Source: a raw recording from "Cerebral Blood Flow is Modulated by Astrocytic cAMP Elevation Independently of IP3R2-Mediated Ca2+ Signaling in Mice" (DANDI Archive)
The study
The authors ask whether a rise in cAMP in astrocytes, which wrap the brain's blood vessels, changes vessel diameter, and whether this needs calcium release through the IP3 receptor type 2. A bacterial adenylyl cyclase that makes cAMP under blue light (bPAC) was expressed in mouse cortical astrocytes by AAV.

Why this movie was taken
It is one of several two-channel recordings from bPAC mice, collected to follow astrocyte cAMP and calcium around blue-light stimulation. It was not selected and may be uneventful. Male C57BL/6j mouse, 11 weeks, somatosensory cortex, two-photon imaging of one field (session label 'region4'). Left: Pink Flamindo, brighter when cAMP rises. Right: GCaMP, brighter when calcium rises. The clock counts stored frames (0 to 149), not true seconds; the real interval and scale are unknown. Both channels go dark at 38 to 40, probably detector shielding during the blue-light pulse, whose time is not stored. Frames 1-150 of 200 are shown, downsized and smoothed, with fixed contrast set separately for each panel; motion and bleaching are uncorrected. Flickering grain and fine ripples are detector noise. Whether the mouse was awake is not stated.

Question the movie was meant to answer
Do astrocyte cAMP and calcium signals change after the blue-light pulse, and if so, when, where and in which direction?

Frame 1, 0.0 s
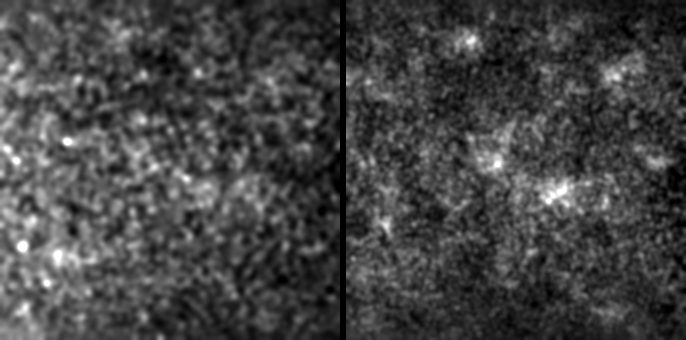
Cortical astrocytes fill this field of somatosensory cortex, each spreading fine processes among the synapses and laying endfeet on nearby vessels. In other work, noradrenaline and other transmitters act on their receptors: Gs-coupled ones raise cAMP, while Gq-coupled ones make IP3, which opens type 2 IP3 receptors and releases calcium from the endoplasmic reticulum. Here bPAC bypasses the receptors, making cAMP directly from ATP under blue light, so the experiment can ask whether cAMP alone rises, and whether calcium follows or changes independently.

Before the pulse, the astrocytes appear to be at baseline, though one frame cannot separate resting signal from ongoing activity. GCaMP is strongest in a handful of scattered patches, the brightest near the centre of the field, which are probably astrocyte somata and thick proximal branches; their brightness may reflect sensor expression as much as calcium. Between them lies a weak haze, probably from fine processes too small to resolve. Pink Flamindo gives a dim, diffuse signal without clear cell outlines, as expected if cAMP is low, although weak expression would look the same. Its few compact bright spots could be sensor aggregates or autofluorescent lipofuscin rather than cAMP hotspots. No vessel wall or endfoot can be identified with confidence.

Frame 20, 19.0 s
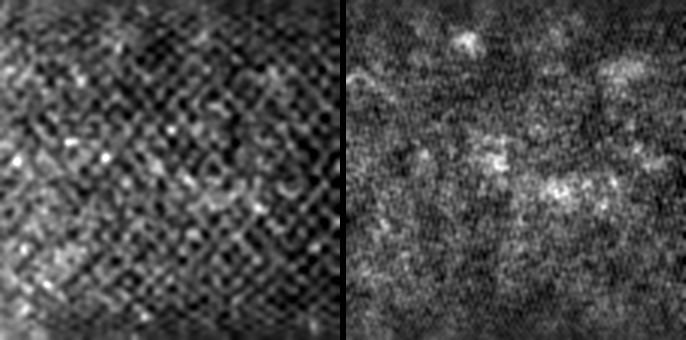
The astrocytes settle to a steady resting level and hold it through this stretch before the pulse. GCaMP starts almost a fifth dimmer across the field, reaches its plateau by 2 on the clock and then stays within about 3%. The same patches hold their positions, and the two near the centre trade places as the brighter one without any calcium signal spreading between them. The opening step could be a small shared calcium rise as recording starts, or the imaging settling, because it brightens haze and somata together. The persistence afterwards fits somata and thick branches with steady resting calcium and sensor content. A thin, curved GCaMP process near the edge of the field shows in some frames and fades in others. It could be a branch or an endfoot along a vessel, but slight focus drift would do the same.

Pink Flamindo runs the other way: it begins 5 to 10% higher and settles by about 6 to 10, which is more like early bleaching than a fall in cAMP. After that it shows no upward trend, so there is no sign of cAMP building up before the blue light. Probably cyclase output and phosphodiesterase breakdown are in balance, with bPAC's dark activity and any activation by the imaging laser too weak or too steady to show.

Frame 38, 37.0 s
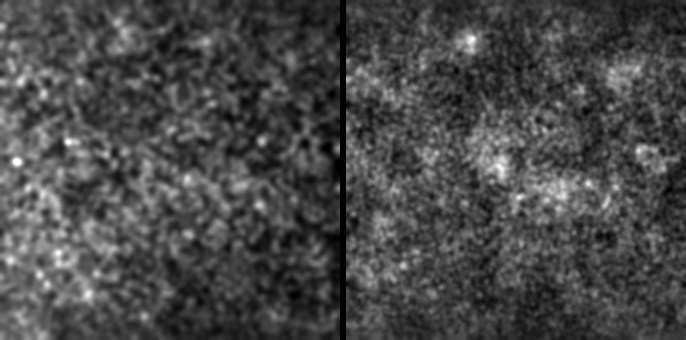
The astrocytes reach the end of the pre-pulse period still at rest, so this stretch is the baseline for judging the blue-light response. The main GCaMP patches stay in place and none recruits its neighbours, so no calcium wave crosses the field. One of the two central patches loses its compact bright core after about 25 on the clock and stays more diffuse. Local calcium there may have eased slightly, but a small focus shift is as likely, because the change is barely larger than the flicker.

Pink Flamindo shows no lasting rise, which again argues against cAMP building up before the light. Two of its compact spots keep returning at nearly the same places while the surrounding signal stays flat. This favours sensor aggregates or lipofuscin over cAMP hotspots, since free cAMP would be expected to spread or be broken down by phosphodiesterases.

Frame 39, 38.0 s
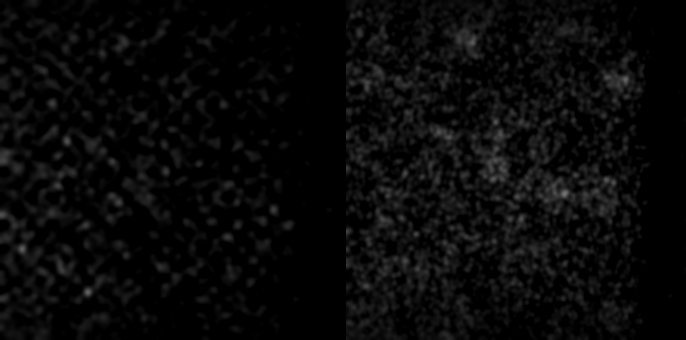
The astrocytes are probably receiving the blue light about now, but their response is hidden: both sensors darken together within one frame, most likely because the detectors are shielded. A real drop in cAMP and calcium would not dim two separate sensors across every cell at once, nor black out one side of each panel. It would also run against bPAC, which should raise cAMP. The main GCaMP patches are still faintly visible in their earlier places, so the same somata and thick branches remain in view and have not shifted grossly.

If the pulse falls here, bPAC's flavin-binding domain absorbs the blue light and switches on the attached cyclase, which turns ATP into cAMP within the astrocytes. In other work this activity outlasts the light by seconds before decaying in the dark, so cAMP could keep building after the detectors recover. Any fast calcium transient confined to this gap would be missed.

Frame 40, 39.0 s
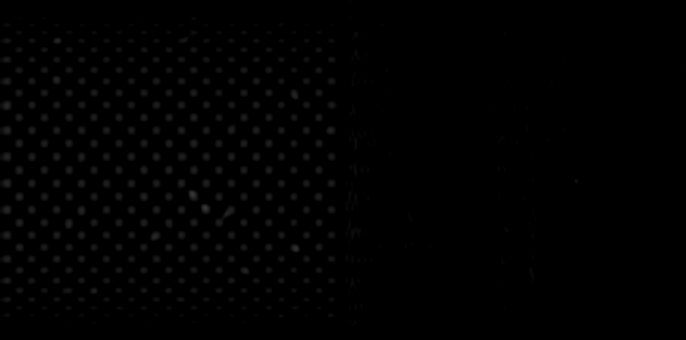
The astrocytes' response cannot be read at this moment: even the GCaMP patches that marked their somata and thick branches a frame ago are gone. Cells cannot clear calcium and lose their resting sensor fluorescence that completely in one frame, so the detectors have probably gone from partly to fully blocked. Blue light would also excite GCaMP directly and flood an open detector, so this darkness fits shielding during the pulse. The evenly spaced dots in the Pink Flamindo panel are an electronic or image-processing pattern, far too regular for astrocyte processes or cAMP hotspots.

If the light is on, bPAC is probably making cAMP faster than phosphodiesterases can break it down, and the cAMP would start to activate protein kinase A and Epac. Nothing here shows this yet. The test comes when the detectors recover: Pink Flamindo should sit above its earlier baseline if cAMP has accumulated, while GCaMP will show whether calcium changed too.

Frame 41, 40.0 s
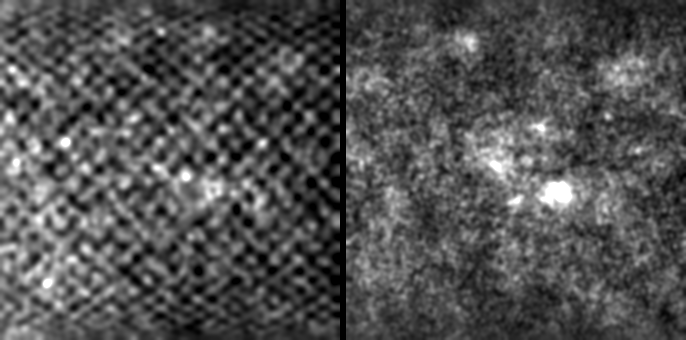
The astrocytes come out of the blackout with both messengers' signals already raised. GCaMP averages about 18% above its pre-pulse level across the field and Pink Flamindo about 12%, each several times its usual frame-to-frame scatter; these percentages come from displayed brightness, so they are approximate. The lower central soma leads, with GCaMP up by nearly half and very compact, while the upper soma and the haze gain much less. That fits calcium release starting earliest or strongest in this cell, although it may have begun unseen during the dark frames.

Pink Flamindo also brightens most at that soma, and more weakly through the haze. If bPAC was lit in the gap, newly made cAMP is the expected cause. Bleed-through from the brighter GCaMP could add to it, and blue light makes some other mApple-based red sensors brighten briefly by photoswitching (PMC4846379). In cultured cells carrying Pink Flamindo without bPAC, blue light alone did little (PMC5544736). The regular pattern spoils local detail but averages out across the field, so it does not explain the shared gain.

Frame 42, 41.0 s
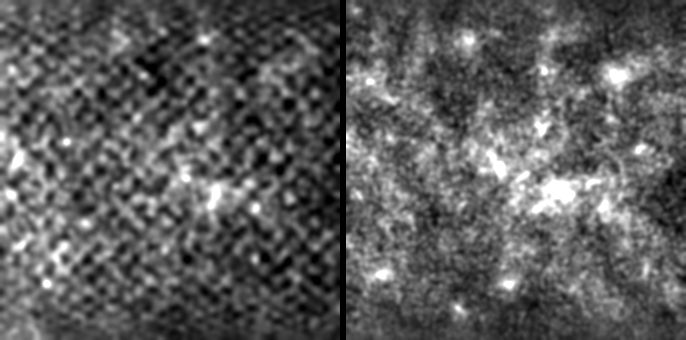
The astrocytes raise calcium across the whole field. GCaMP now averages about 50% above its pre-pulse level, and nearly every part of the field takes part: somata, branches and the haze of fine processes. The lower central soma is about 60% up and the patch toward one corner about 75%, while structures lost in the haze a frame ago now stand out. The gain varies widely from place to place, and cells hold their positions, so neither a recovering detector nor a shift of the tissue accounts for it.

No front crosses the field. The near-simultaneous onset suggests a shared trigger. That might be bPAC-made cAMP promoting calcium release, or arousal by the light, with noradrenaline driving Gq, IP3 and type 2 IP3 receptors; this frame cannot separate them. Inside the lower central cell there is a local order: its soma was already bright at 40, whereas the processes beside it rise only now, which suggests spread along one astrocyte.

Pink Flamindo climbs further, to about 17% above its earlier level, most clearly at the lower central soma. Rising cAMP is the simplest reading if bPAC was lit, but GCaMP bleed-through could supply much of the gain while calcium is this high.

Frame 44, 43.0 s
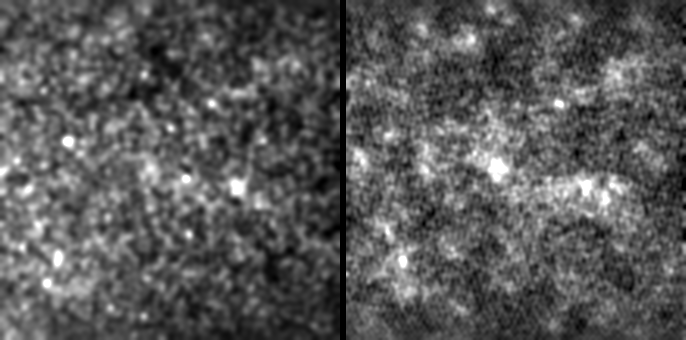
The astrocytes hold the field-wide calcium rise at 42 and begin to bring it down at 43, when GCaMP falls from about 50% to 35% above its pre-pulse level. The cells do not peak together. The lower central soma is already declining, while the processes beside it reach their maximum at 42, at more than double their resting signal, and stay nearly as bright at 43. This order, soma first and neighbouring processes one or two frames later, fits calcium spreading within one astrocyte. The other central soma also peaks at 42. Pumps returning calcium to the endoplasmic reticulum and out of the cell would explain the decline, and changes in which small spots are bright are expected as individual processes rise and recover.

Pink Flamindo reaches its highest level, about 20% above baseline at 42 and nearly the same at 43, as GCaMP starts to fall. The regular pattern has gone, so it cannot be producing this gain. Several Pink Flamindo spots match bright GCaMP structures, so some bleed-through is likely locally, but the delayed fall favours a real, slower cAMP signal beneath it. Other compact spots stay fixed without a GCaMP partner, as aggregates or lipofuscin would.

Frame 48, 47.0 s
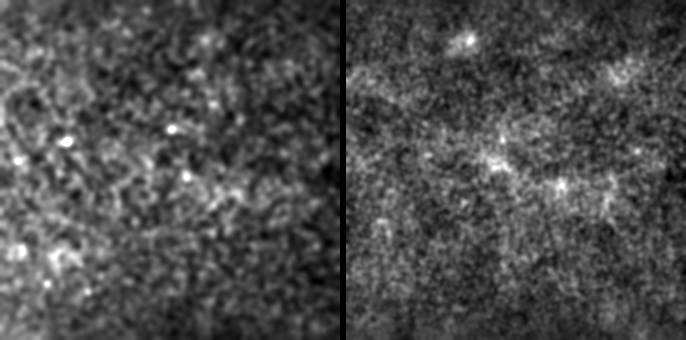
The astrocytes clear most of their calcium rise while the cAMP signal stays up. GCaMP is about 15% above its pre-pulse level at 44 and within about 4% of it by 47, so the surge lasted some six stored frames. All the main patches follow the same course and the cells do not move, which fits pumps returning calcium to the endoplasmic reticulum and out of the cell better than a focus shift. One compact spot toward a corner is among the last to fade.

Pink Flamindo behaves differently: it stays 10 to 13% above baseline throughout 44 to 47, across the haze as well as the somata. Judged by the ratio at the calcium peak, GCaMP bleed-through could now supply only a percent or two, so this persisting part is a separate signal. The likely source is cAMP made by bPAC, which in other cells outlasts a brief light pulse by seconds because the enzyme and the cAMP both decay slowly. A slow recovery from photoswitching of the sensor remains an alternative that no light-only control here excludes.

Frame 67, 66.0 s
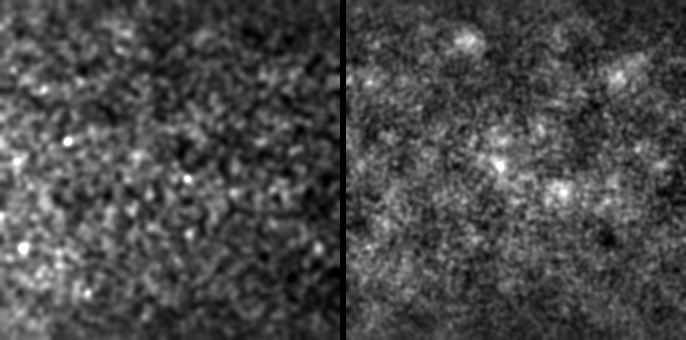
The astrocytes return to rest in two steps: calcium is already back, and the cAMP signal now follows. GCaMP stays within a few percent of its pre-pulse level from 48 to 66 and marks the same somata and thick branches, with the central patches alternating between diffuse and compact as they did before the pulse. No second calcium response appears.

Pink Flamindo's diffuse signal is still about 10% above baseline from 48 to 53, falls to about 4% by 58 to 62 and is level with baseline by 65 to 66. The lower central soma keeps a raised Pink Flamindo signal through this decline although its GCaMP is at rest. That separation in time is what slow cAMP and fast calcium would give: probably bPAC's activity is ending in the dark and phosphodiesterases are removing the cAMP. Bleaching would lower the signal too, but not from a step that began at the pulse. The regular pattern recurs at 52 to 55 without altering the course of the average. The compact spots stay at fixed places, as aggregates or lipofuscin would.

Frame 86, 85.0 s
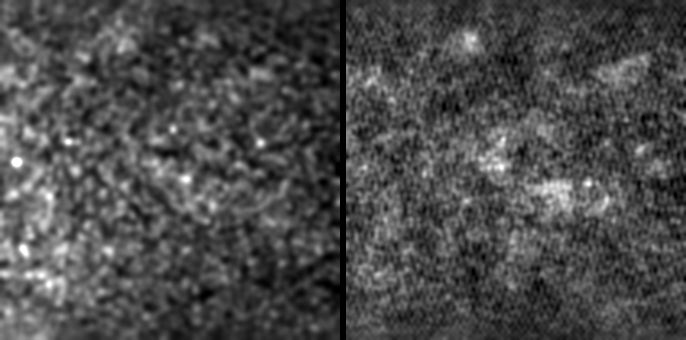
The astrocytes stay near their resting state through 85, with neither a second cAMP rise nor a calcium wave. GCaMP keeps marking the same somata and thick branches. At 85 the lower central patch looks broader, with small bright spots and a short curved segment beside it. This is the place where processes brightened strongly after the soma at 41 to 43, but its signal is now at its resting level, so it is more likely a lasting structure of the same astrocyte seen sharply than a new calcium rise.

Pink Flamindo's diffuse signal stays within a few percent of its pre-pulse level and does not climb. Its compact spots fade and return at fixed places, again favouring aggregates or lipofuscin over spreading cAMP. The cAMP raised after the pulse has apparently been cleared, as expected if bPAC's activity has decayed in the dark and phosphodiesterases have caught up. Bleaching could still mask a slow, weak residue.

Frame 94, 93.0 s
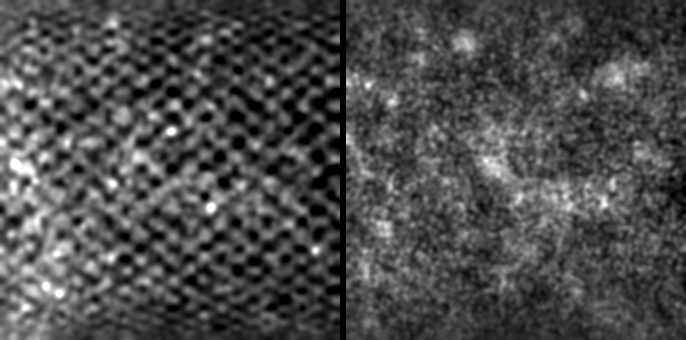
The astrocytes remain near rest, with no calcium wave and no cAMP rise. GCaMP keeps marking the same somata and thick branches. By 92 to 93 the lower central patch loses its compact core and becomes a beaded strip reaching toward its neighbour, while a few small spots stand out near the field's edge at 93. In the same two frames the tissue moves bodily by slightly under 1% of the field's width, with little change in the field's GCaMP level. A small movement that brings other processes into focus therefore explains the new shapes better than calcium release does. Signal beside the lower patch recurs where the curved segment appeared at 85, which favours a lasting branch over a transient there.

Pink Flamindo shows no diffuse gain through 89. The regular pattern then returns at 90 and dominates by 92 to 93, so the stronger contrast is not cAMP. Averaged across the field, the signal stays near its pre-pulse level, though a small local change would be hidden. The bright spot near the field's edge persists through most frames, as an aggregate or lipofuscin would.

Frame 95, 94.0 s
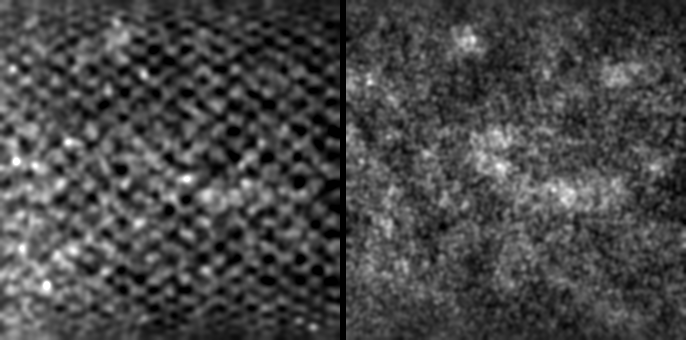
The astrocytes stay near rest, and the small calcium changes suspected at 93 do not last. The lower central GCaMP patch regains a compact core within one frame, and the small spots that stood out near the field's edge fade. The other main patches hold their places and no signal passes between them. A reversal this quick fits flicker or a slight focus shift better than calcium release and clearance in fine processes, although very brief local transients cannot be excluded.

Pink Flamindo still cannot report cAMP reliably, because the regular pattern persists, a little weaker. Several bright spots from 93 vanish and others appear, whereas two near the field's edge remain, as aggregates or lipofuscin would. Faint clusters at the lower central GCaMP patch and at one upper patch probably mark the same somata, seen through shared sensor expression or GCaMP bleed-through. Neither shows that bPAC has raised cAMP there.

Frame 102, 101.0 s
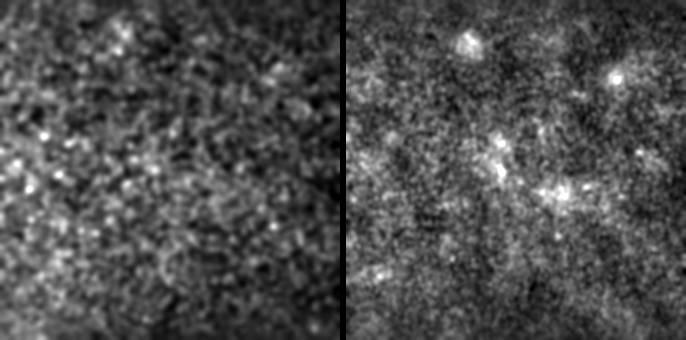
The astrocytes stay near rest until the tissue moves, and then raise calcium together at 101. From 98 the field shifts by about 1% of its width and stays displaced, while GCaMP rises only about 4 to 6%. At 101 GCaMP steps up to about 16% above its pre-pulse level, with more than half the field taking part. The upper patch gains most, and the one toward the corner and both central patches also brighten. The displacement alone did not do this for three frames, nor did the similar shift at 92 to 93, so a shared calcium rise is more likely than a change of focus. It is much weaker than the surge after the blackout.

Tissue movement followed by shared astrocyte calcium fits a body movement or arousal, with noradrenaline acting through Gq and IP3, as a startle does in awake mice (PMC6981284). Whether this mouse was awake is not stated, so that is a guess. Nothing marks a second light pulse.

Pink Flamindo's regular pattern fades by 96 to 98. Its average then varies between baseline and about 9% above it from 98 to 101, too unsteadily to call a cAMP rise yet. The faint cluster matching the upper GCaMP patch remains, which ties it to that soma through sensor expression.

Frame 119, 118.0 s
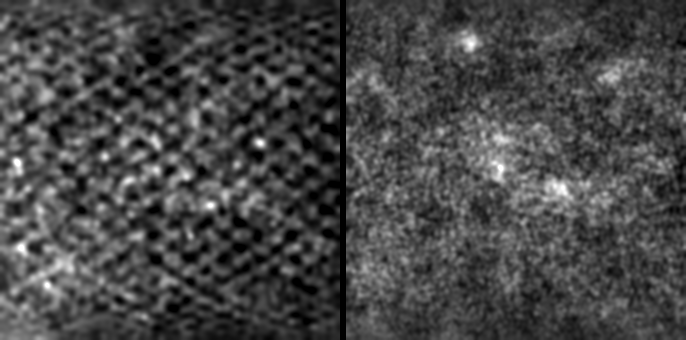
The astrocytes complete a second shared calcium event and then return to rest. GCaMP stays about 17 to 19% above its pre-pulse level from 102 to 104, falls by 106, lingers near 10% at 107 to 110 and is back by 111. Processes near one edge of the field join most strongly, more than doubling at 103 to 104 before falling back within a frame, and those below the curved segment also rise. This local calcium response occurs without matching brightening of the Pink Flamindo spot there, so it is not a shared autofluorescent granule passing through focus. No front crosses the field. The tissue is still displaced until 104 and again at 108 to 110, so movement may contribute to the smaller later rise.

Pink Flamindo's diffuse signal is also raised, by about 7 to 16% at 102 to 106, and returns to baseline by 109 to 111. The gain exceeds what bleed-through from so small a GCaMP rise would supply, so a modest cAMP increase is possible; movement into a brighter plane is the main alternative. From 112 to 118 Pink Flamindo sits about 5% below its pre-pulse level while GCaMP does not, which suggests bleaching or a slightly different plane rather than any cAMP rise. The regular pattern at 118 hides local changes.

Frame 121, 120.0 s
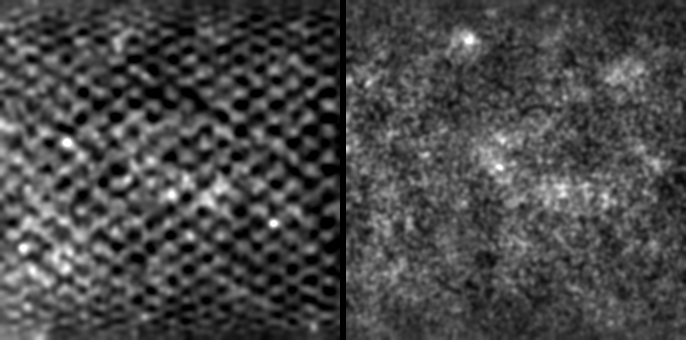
The astrocytes stay near rest, and neither messenger shows a lasting change. GCaMP keeps marking the same somata and thick branches, but the lower central patch loses its compact core by 120 and becomes a beaded strip along one side. Part of that strip was already present at 119, and a similar shape appeared at 93, so it is probably a lasting branch of the same astrocyte seen at a slightly different focus. A small calcium redistribution is possible, but it would be no larger than earlier flicker.

Pink Flamindo's regular pattern strengthens and hides any modest cAMP change. Two bright spots present at 118 and 119 are gone at 120 while two others appear, none with a clear GCaMP partner; cAMP would not be expected to switch between isolated points this way. A faint Pink Flamindo cluster at the lower central soma persists as GCaMP there becomes more diffuse, which slightly favours sensor expression over bleed-through but does not show a cAMP rise.

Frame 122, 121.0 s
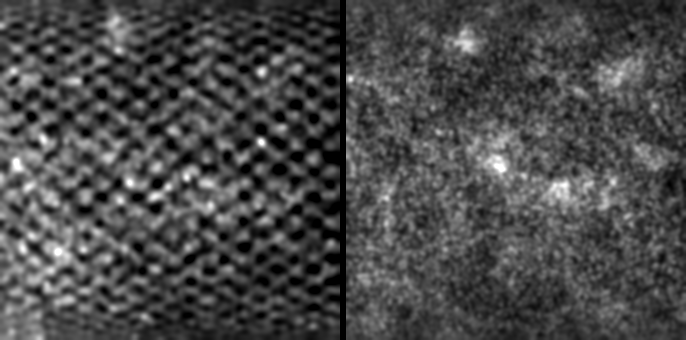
The astrocytes stay near rest, and the calcium redistribution considered at 120 does not hold. The lower central GCaMP patch regains a compact core within one frame while its side strip remains, as expected of a lasting branch. Its central neighbour also sharpens and the upper patch becomes more diffuse. These opposite, single-frame changes fit flicker or slight tissue movement better than coordinated calcium release, and no signal travels between the cells. A fine GCaMP process is faintly visible near the field's edge, possibly the curved one seen before the pulse.

Pink Flamindo shows no readable cAMP rise beneath the regular pattern. Its cluster at the upper soma remains as GCaMP there softens, which favours sensor expression over bleed-through. However, the lower central cluster that I called persistent at 120 is now hard to separate from the pattern. Some bright isolated spots change within one frame, as noise would, but others recur at the same places as before, so they are more likely fixed granules or sensor aggregates than cAMP hotspots.

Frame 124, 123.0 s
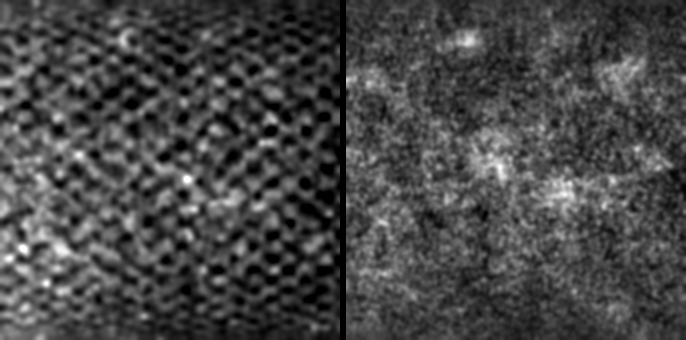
The astrocytes stay near rest, with no cAMP rise or shared calcium event to read. GCaMP still marks the same somata and thick branches. The upper-left of the two central patches, compact at 121, stretches at 122 and is diffuse by 123, while its lower neighbour stays in place. The corner patch and faint signal at the opposite edge vary by no more than earlier flicker, so focus drift or noise explains this better than calcium release.

Pink Flamindo's regular pattern weakens slightly by 123, but the signal beneath it does not climb. Its cluster at the upper soma is hard to pick out by eye at 122, and a small curved mark remains at 123, yet the average brightness there stays above its surroundings in both frames. It also does not follow GCaMP at that soma from frame to frame, which argues against bleed-through and favours steady sensor content. A few isolated spots recur at nearly the same places, as lipofuscin or aggregates would, or possibly through the pattern itself.

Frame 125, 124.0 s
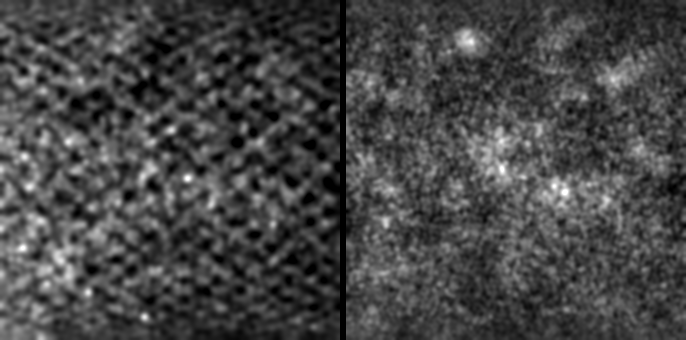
The astrocytes stay near rest, with no shared calcium event and no cAMP rise that can be read. GCaMP becomes more compact in the upper patch and regains small bright cores in the lower central one, while the corner patch narrows into a short strip, possibly a soma with a branch. These places have sharpened and softened before without recruiting neighbours, so slight focus drift or flicker explains them better than calcium release.

Pink Flamindo's regular pattern weakens and breaks up, yet the signal beneath it does not climb. Two bright spots, one near the centre and one near the field's edge, stay in place as the pattern around them changes. Neither has a clear GCaMP partner, which favours lipofuscin or sensor aggregates over the pattern-based origin I allowed at 123. The curved mark at the upper soma loses its outline as the pattern weakens, but the soma itself stays brighter than its surroundings in Pink Flamindo, as expected of sensor held in that cell.

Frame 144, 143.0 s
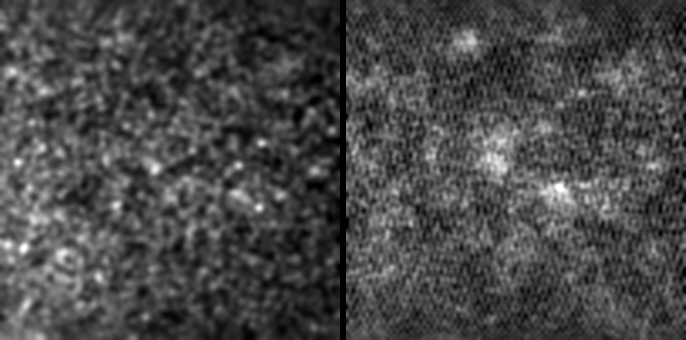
The astrocytes stay near rest, and with Pink Flamindo's regular pattern largely gone from 127, its diffuse signal shows no late cAMP rise. It sits about 4% below its pre-pulse level, which is more like bleaching than a fall in cAMP. By now bPAC's activity has probably decayed and phosphodiesterases have cleared the cAMP raised after the pulse.

GCaMP stays within about 5% of its pre-pulse level and marks the same somata and thick branches. At 130 a beaded strand appears between the corner patch and the centre, then mostly fades, more like a fine process passing through focus than a calcium wave, since no front travels along it. The central patches soften by 137 and are compact again at 143, while the corner patch, broad at 140, weakens.

The central Pink Flamindo spot recurs at one place through 140, supporting an aggregate or lipofuscin granule, but is dimmer and lost to the eye at 143. Its loss alongside these opposite GCaMP changes favours a slight focus shift over coordinated calcium release, though the fine ripple now in GCaMP also makes small transients harder to judge.

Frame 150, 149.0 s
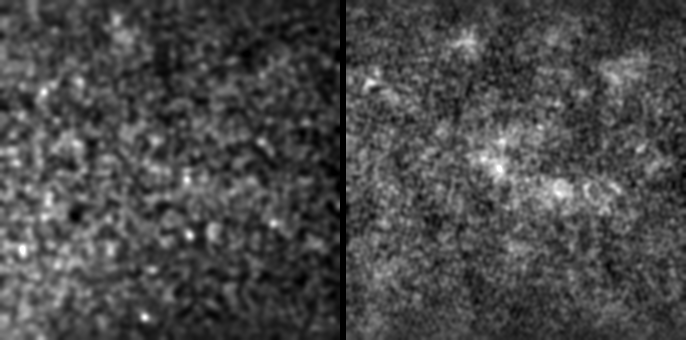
The astrocytes end this stretch near rest, with no late calcium wave and no cAMP rise. GCaMP marks the same somata and thick branches, and none recruits its neighbours. At 149 a curved, ring-like segment stands out beside the lower central patch, about where one appeared at 85, and a short branched structure sharpens near the field's edge, where a spot was already bright at 144. Recurrence at fixed places suggests lasting processes at changing focus, though brief local calcium rises in them remain possible.

Pink Flamindo's diffuse signal does not climb and remains about 3% below its pre-pulse level. Its central spot, dim at 143, returns to the same place from 145 to 149, as a granule or aggregate would. The cluster at the upper soma persists without the regular pattern and does not follow GCaMP there, so sensor expression is its likeliest source. Neither messenger has changed lastingly: calcium surged across the field at 40 to 44 and recovered, the cAMP signal rose with it and took until about 58 to 65 to fall back, and the weaker shared event at 101 to 110 has also passed.

